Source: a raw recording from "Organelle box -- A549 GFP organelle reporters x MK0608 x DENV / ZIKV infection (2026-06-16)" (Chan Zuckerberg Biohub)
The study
Live human A549 lung adenocarcinoma cells carrying one GFP organelle marker and one mCherry virus reporter are left uninfected or infected with the matching virus (dengue or Zika), with MK-0608, a chemical inhibitor of viral genome replication, or its solvent DMSO.

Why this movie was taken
It is one of 16 fields of the dengue plus MK-0608 (30 µM) condition with this marker; uninfected and DMSO wells serve for comparison. Nobody chose it for what it shows. Top left: GFP-TOMM20 (mitochondrial outer membrane), maximum projection that may miss part of the cell depth. Top right: label-free phase, one plane. Bottom left: mCherry pAL40, a dengue infection sensor; from general knowledge, such sensors are anchored in the endoplasmic reticulum and are built to move to the nucleus if viral protease cuts them. Bottom right: merge, GFP green, mCherry magenta. Spinning-disk confocal, 0.353 µm per pixel, four frames at 0, 6, 12 and 18 h after the first; filming began a few hours after virus was added, dose not given. Fixed contrast, gamma 0.7; bright parts can saturate. No bleaching, drift or focus correction; events between frames are unseen.

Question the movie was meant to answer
In dengue-exposed cells given MK-0608, do sensor distribution, mitochondria or cell appearance change over 18 h, and in which cells?

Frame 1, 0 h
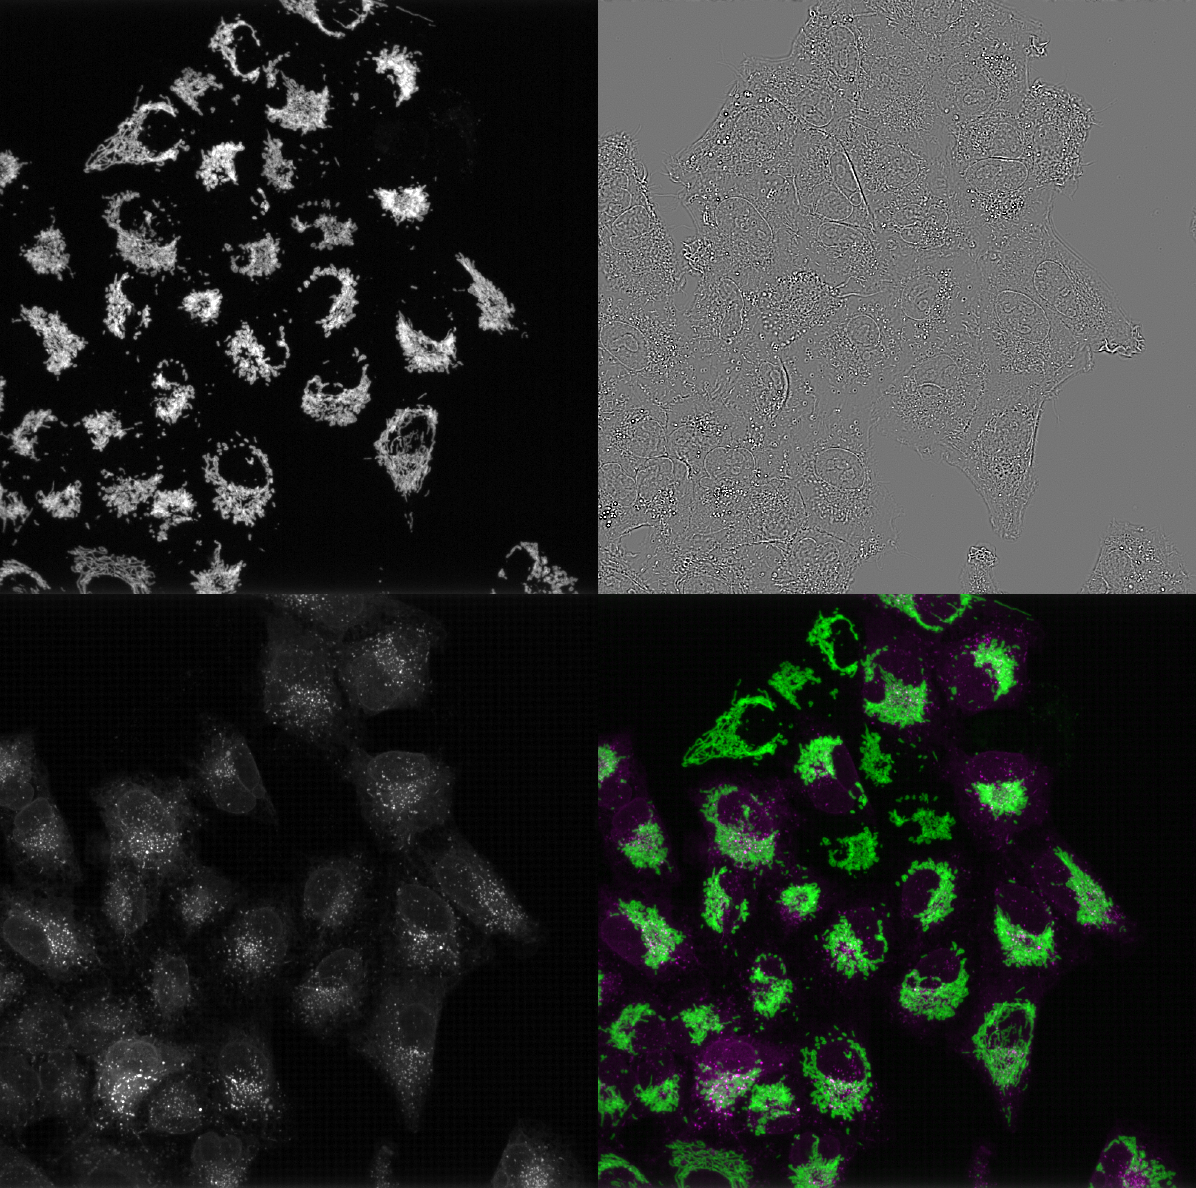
These A549 cells form a spread, flat epithelial island with open borders, and each carries a mitochondrial network that makes ATP and also hosts MAVS, the outer-membrane adaptor for RNA-virus sensing. In dengue infection generally, the viral RNA is translated at the ER, and the NS2B-NS3 protease cuts the polyprotein before the polymerase copies the genome in remodelled ER membranes. MK-0608, a nucleoside analogue, blocks that copying, so little new protease should accumulate and the ER-tethered sensor should stay uncut. The test is whether any cell nevertheless moves sensor into its nucleus.

At this start most sensor-expressing cells keep the reporter in the cytoplasm, with a faint nuclear rim consistent with ER and nuclear envelope, and no clear nuclear filling. The many perinuclear puncta are probably lysosomes or aggregates holding acid-resistant mCherry. One cell in the crowded lower-left region expresses far more, but its nucleus is still outlined by a sensor-rich rim and is about as bright as the surrounding cytoplasm, so it shows no release either. Several cells near the upper-left border have mitochondria but almost no sensor, so they cannot report infection.

TOMM20 shows mitochondria gathered beside the nucleus, mostly short rods, whereas a few cells, including two at the island's edge, hold long tubules. That variation is present already and cannot by itself be assigned to virus or drug.

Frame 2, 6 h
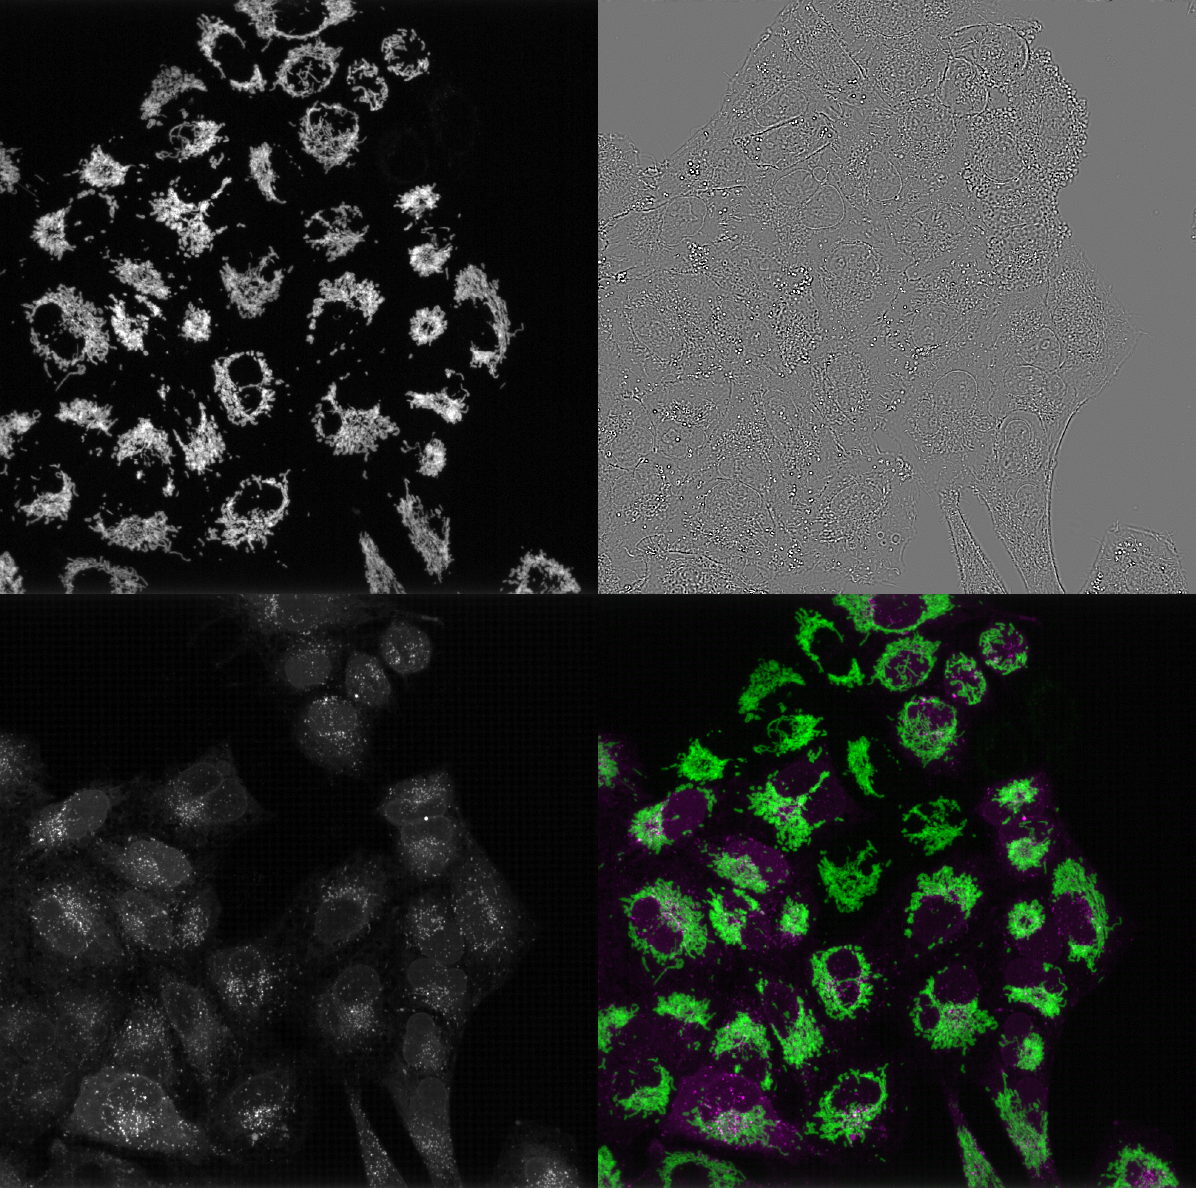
The cells keep migrating and probably dividing, with no sign of widespread damage. The field now holds more cells, including small, compact ones stacked along the right border and two small rounded ones near the top, with mitochondria wrapped around or over their nuclei. These look like recent daughters, although no division was caught and migration could also add cells.

The sensor remains largely cytoplasmic and punctate, but a few cells at the left and in the right-hand stack now have a faint, even nuclear signal that matches or slightly exceeds the cytoplasm. Protease made from incoming genomes could release some reporter even with copying blocked. Sensor trapped as nuclei re-form after mitosis, or signal from above and below the nucleus in thicker cells, could look the same, so this is not yet evidence of infection. The brightest cell has spread without its nucleus clearly standing out.

TOMM20 still marks mixed rods and tubules. Their arrangement follows each cell's changing shape, with no shared fragmentation or collapse.

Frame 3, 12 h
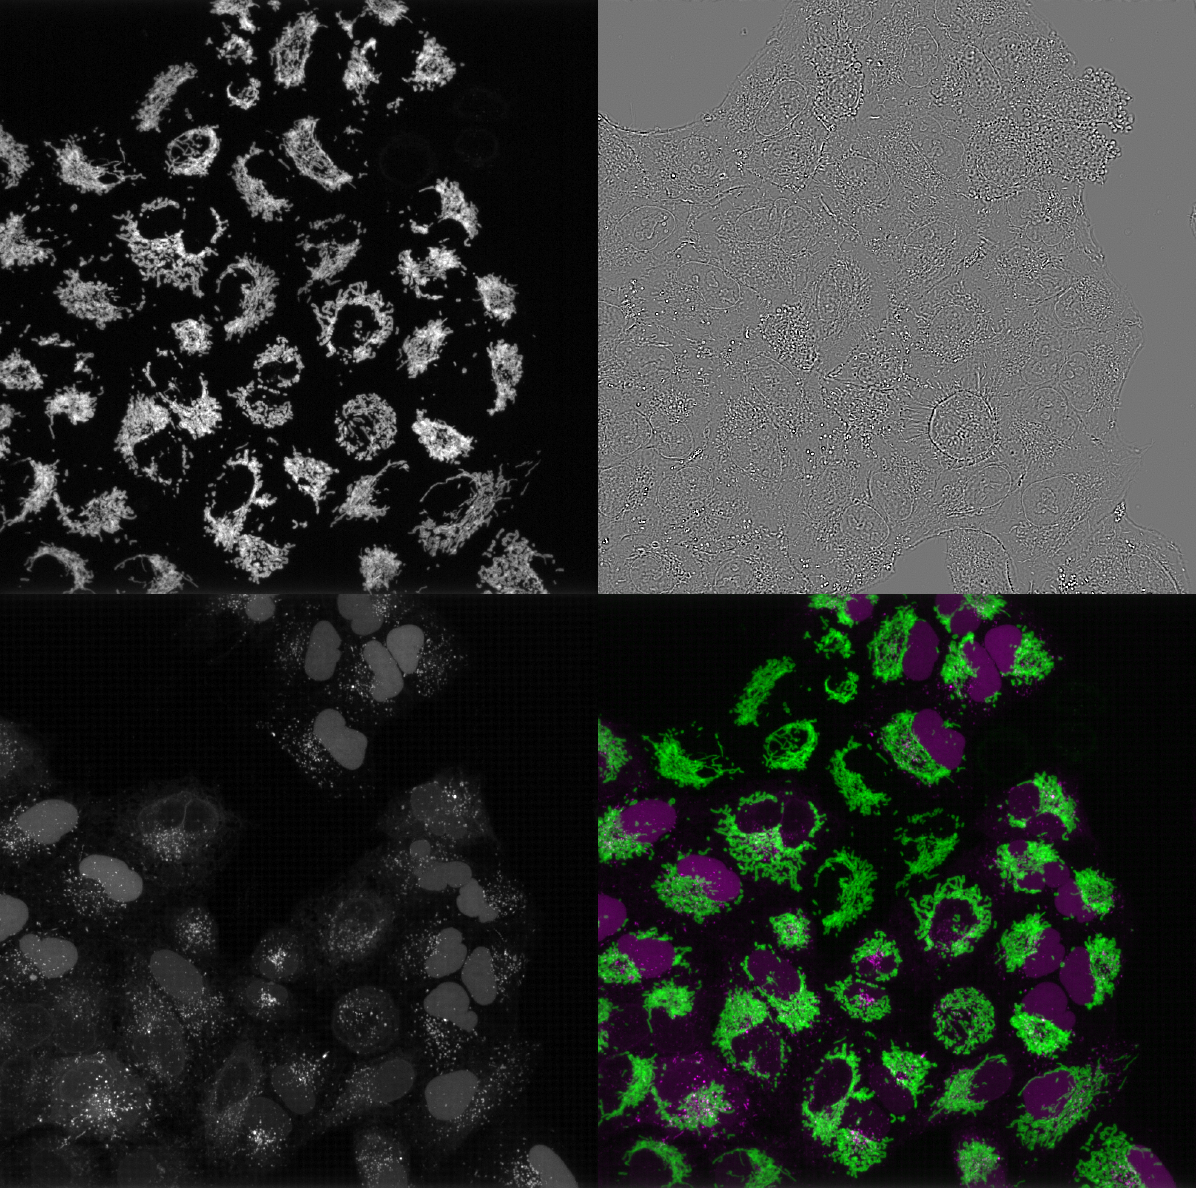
Dengue protease is now probably active in many of these cells despite MK-0608. Roughly half of the sensor-expressing cells, including those in the top cluster, along the left side and in the right-hand stack, have evenly filled nuclei brighter than their cytoplasm, as expected if the ER-tethered reporter has been cut. Mitosis or out-of-focus signal explains this poorly, since most of these cells are flat and interphase. The faint nuclear signal at 6 h in the same neighbourhoods was therefore probably early cleavage. Translation of incoming genomes, or incomplete inhibition of copying, could supply the protease; the sensor cannot separate them.

Other cells, including the brightest, still hold sensor mainly in the cytoplasm. One has rounded up with retraction fibres and dispersed mitochondria, as in mitosis.

Several sensor-filled nuclei are indented, with TOMM20 networks massed on one side. Sensor-negative cells show similar caps, and no mitochondrial fragmentation tracks with cleavage.

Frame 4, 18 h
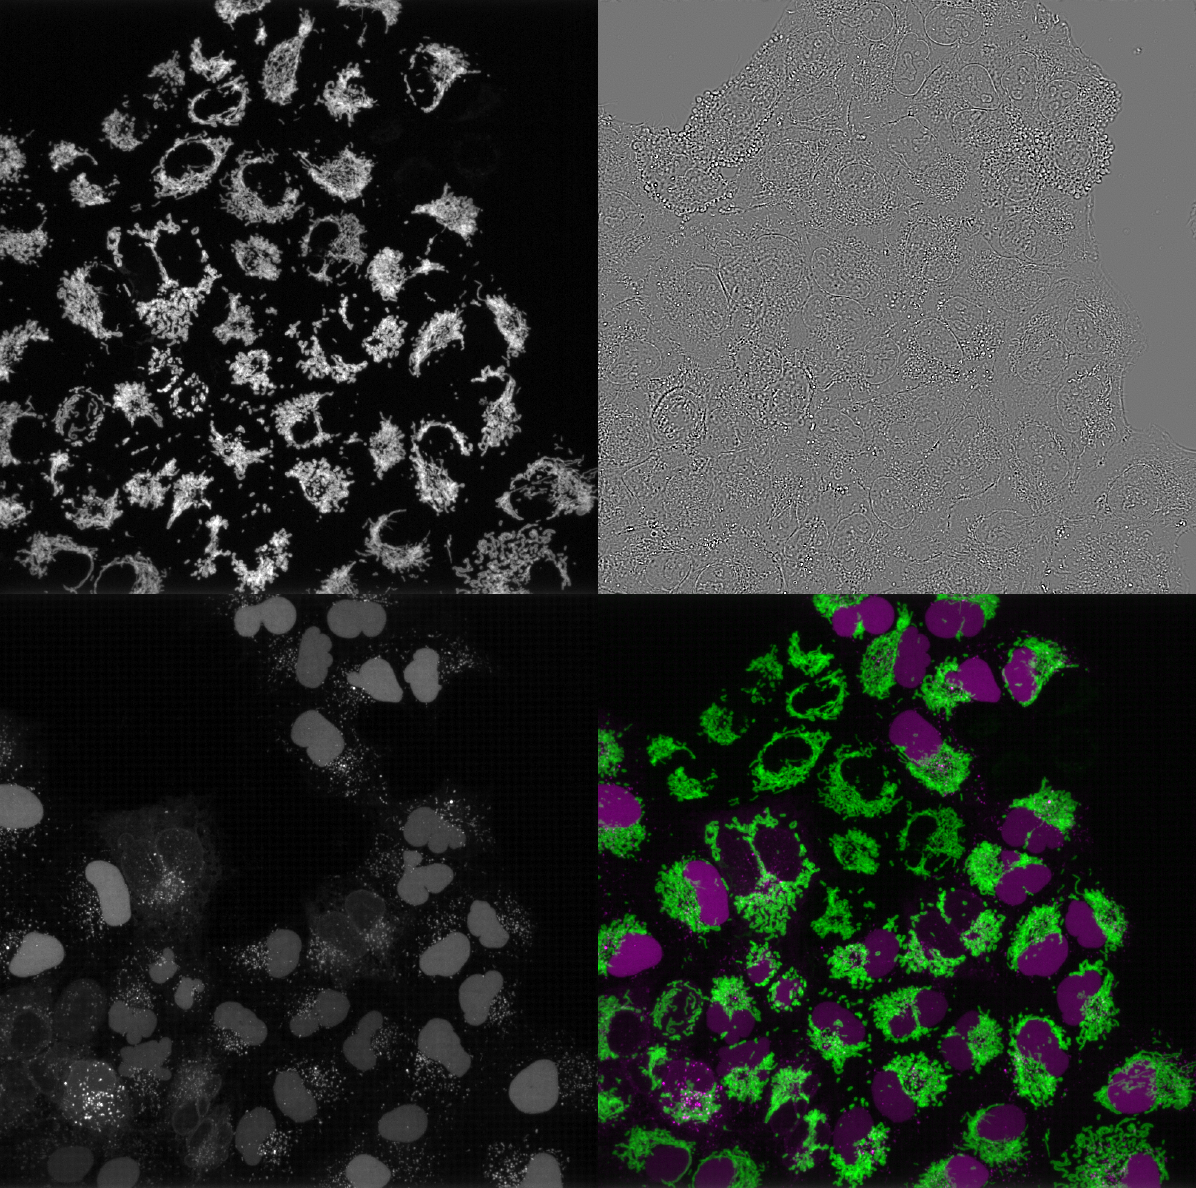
Sensor cleavage has spread to most sensor-expressing cells, so dengue protease is probably still accumulating despite MK-0608. Cells in the centre and along the bottom, largely cytoplasmic at 12 h, now have evenly filled nuclei and less cytoplasmic haze, as if ER-tethered reporter had been released and imported. Nuclei already filled at 12 h are about 1.2 to 1.7 times brighter. The staggered timing could reflect different starting doses, slow protein build-up, incomplete inhibition or new infection. Leakage caused by drug or time is unlikely: sampled uninfected fields, with or without MK-0608, keep sensor cytoplasmic with dark, rimmed nuclei at this age.

A large binucleate cell at centre-left, a crowded lower-left group and a few others keep ER-like sensor with dark nuclei. The brightest cell, probably the same one, is now compact, and its nucleus has become somewhat brighter than most of its cytoplasm, as in early release, with coarse puncta beside it.

Two small neighbouring cells with compact, sensor-filled nuclei and short mitochondria are probably recent daughters, and another cell has rounded up nearby. Elsewhere TOMM20 shows networks pressed beside nuclei, some lobed. The uncut binucleate cell has thick, short mitochondria, so that shape does not track cleavage. No widespread death is evident.

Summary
Dengue RNA is translated at the ER, producing a protease that can cut the ER-tethered sensor and release mCherry to the nucleus. MK-0608 should block genome copying and so limit new protease. At 0 h these A549 cells hold sensor in the cytoplasm, in faint nuclear rims and in perinuclear puncta. By 6 h the island is more crowded and a few cells have ambiguous nuclear signal. By 12 h roughly half of the sensor-expressing cells have filled nuclei, and by 18 h most do, with little cytoplasmic haze left. Sampled uninfected fields, with or without the drug, show no such filling over 18 h, so dengue protease is the likely cause. It could be made from incoming genomes, from incompletely inhibited copying, or both; the drug's reported half-inhibitory concentration for flaviviruses including dengue is 5 to 15 µM (PMC4862633), not far below the 30 µM used. Some cells remain uncut, and the brightest shows a nuclear excess only at 18 h. Mitochondria keep varying between rods and tubules, without a shared collapse or fragmentation. Continued spreading, a rounded mitotic-looking cell at 12 h and probable daughters at 18 h argue against widespread toxicity, although no division was followed to completion.

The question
Largely answered for the sensor. It is cytoplasmic at 0 h, equivocal at 6 h, nuclear in many cells at 12 h and in most sensor-expressing cells at 18 h. The top cluster, left side and right-hand stack switch earlier; many central and bottom cells follow by 18 h. A large binucleate cell, a crowded lower-left group and a few others stay uncut. By a strict test (nucleus at least three times brighter than its surroundings), this field has 0 filled nuclei at 6 h, 11 at 12 h and 25 at 18 h, and a second field of the well is similar. Two dengue plus DMSO fields have 26 and 33 at 12 h and 34 and 40 at 18 h, with some clearly filled already at 6 h. MK-0608 therefore seems to delay and reduce sensor release without preventing it, but cell density and expression differ and each condition is one well. A related ER-to-nucleus reporter in dengue-infected U2OS cells began to switch about 8 h after infection and stayed unchanged in mock cells (PMC9640912). Mitochondria change with cell shape, and no consistent alteration tracks with sensor release. Cells show crowding, nuclear indentation and some granularity, but no widespread death.

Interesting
Many sensor-filled nuclei are kidney-shaped or lobed at 12 and 18 h, often with mitochondria massed at the indentation. Uninfected fields also contain indented and bilobed nuclei with organelles in the notch, so the shape is not specific to infection; filling mainly makes it easier to see. Whether infection deepens it is open. Staining lamin, ER and double-stranded RNA in infected and uninfected cells would test it.

Perinuclear puncta persist after nuclear filling and are equally present in uninfected cells, so some mCherry is probably in lysosomes or aggregates that protease cannot release. I am moderately confident of this. LysoTracker and a cleavage-resistant sensor would test it.

Near the upper-right border, cells with barely detectable TOMM20 and no clear sensor are full of dense, refractile granules in phase, from 0 h onward. By 18 h similar granules also edge upper-left border cells that have ordinary TOMM20 but no sensor, and uninfected wells contain such cells too. The granularity is therefore a background state of this culture, perhaps vacuoles, surface blebs or lipid, and not a sign of infection or of losing both transgenes. Lipid and viability stains would identify it.

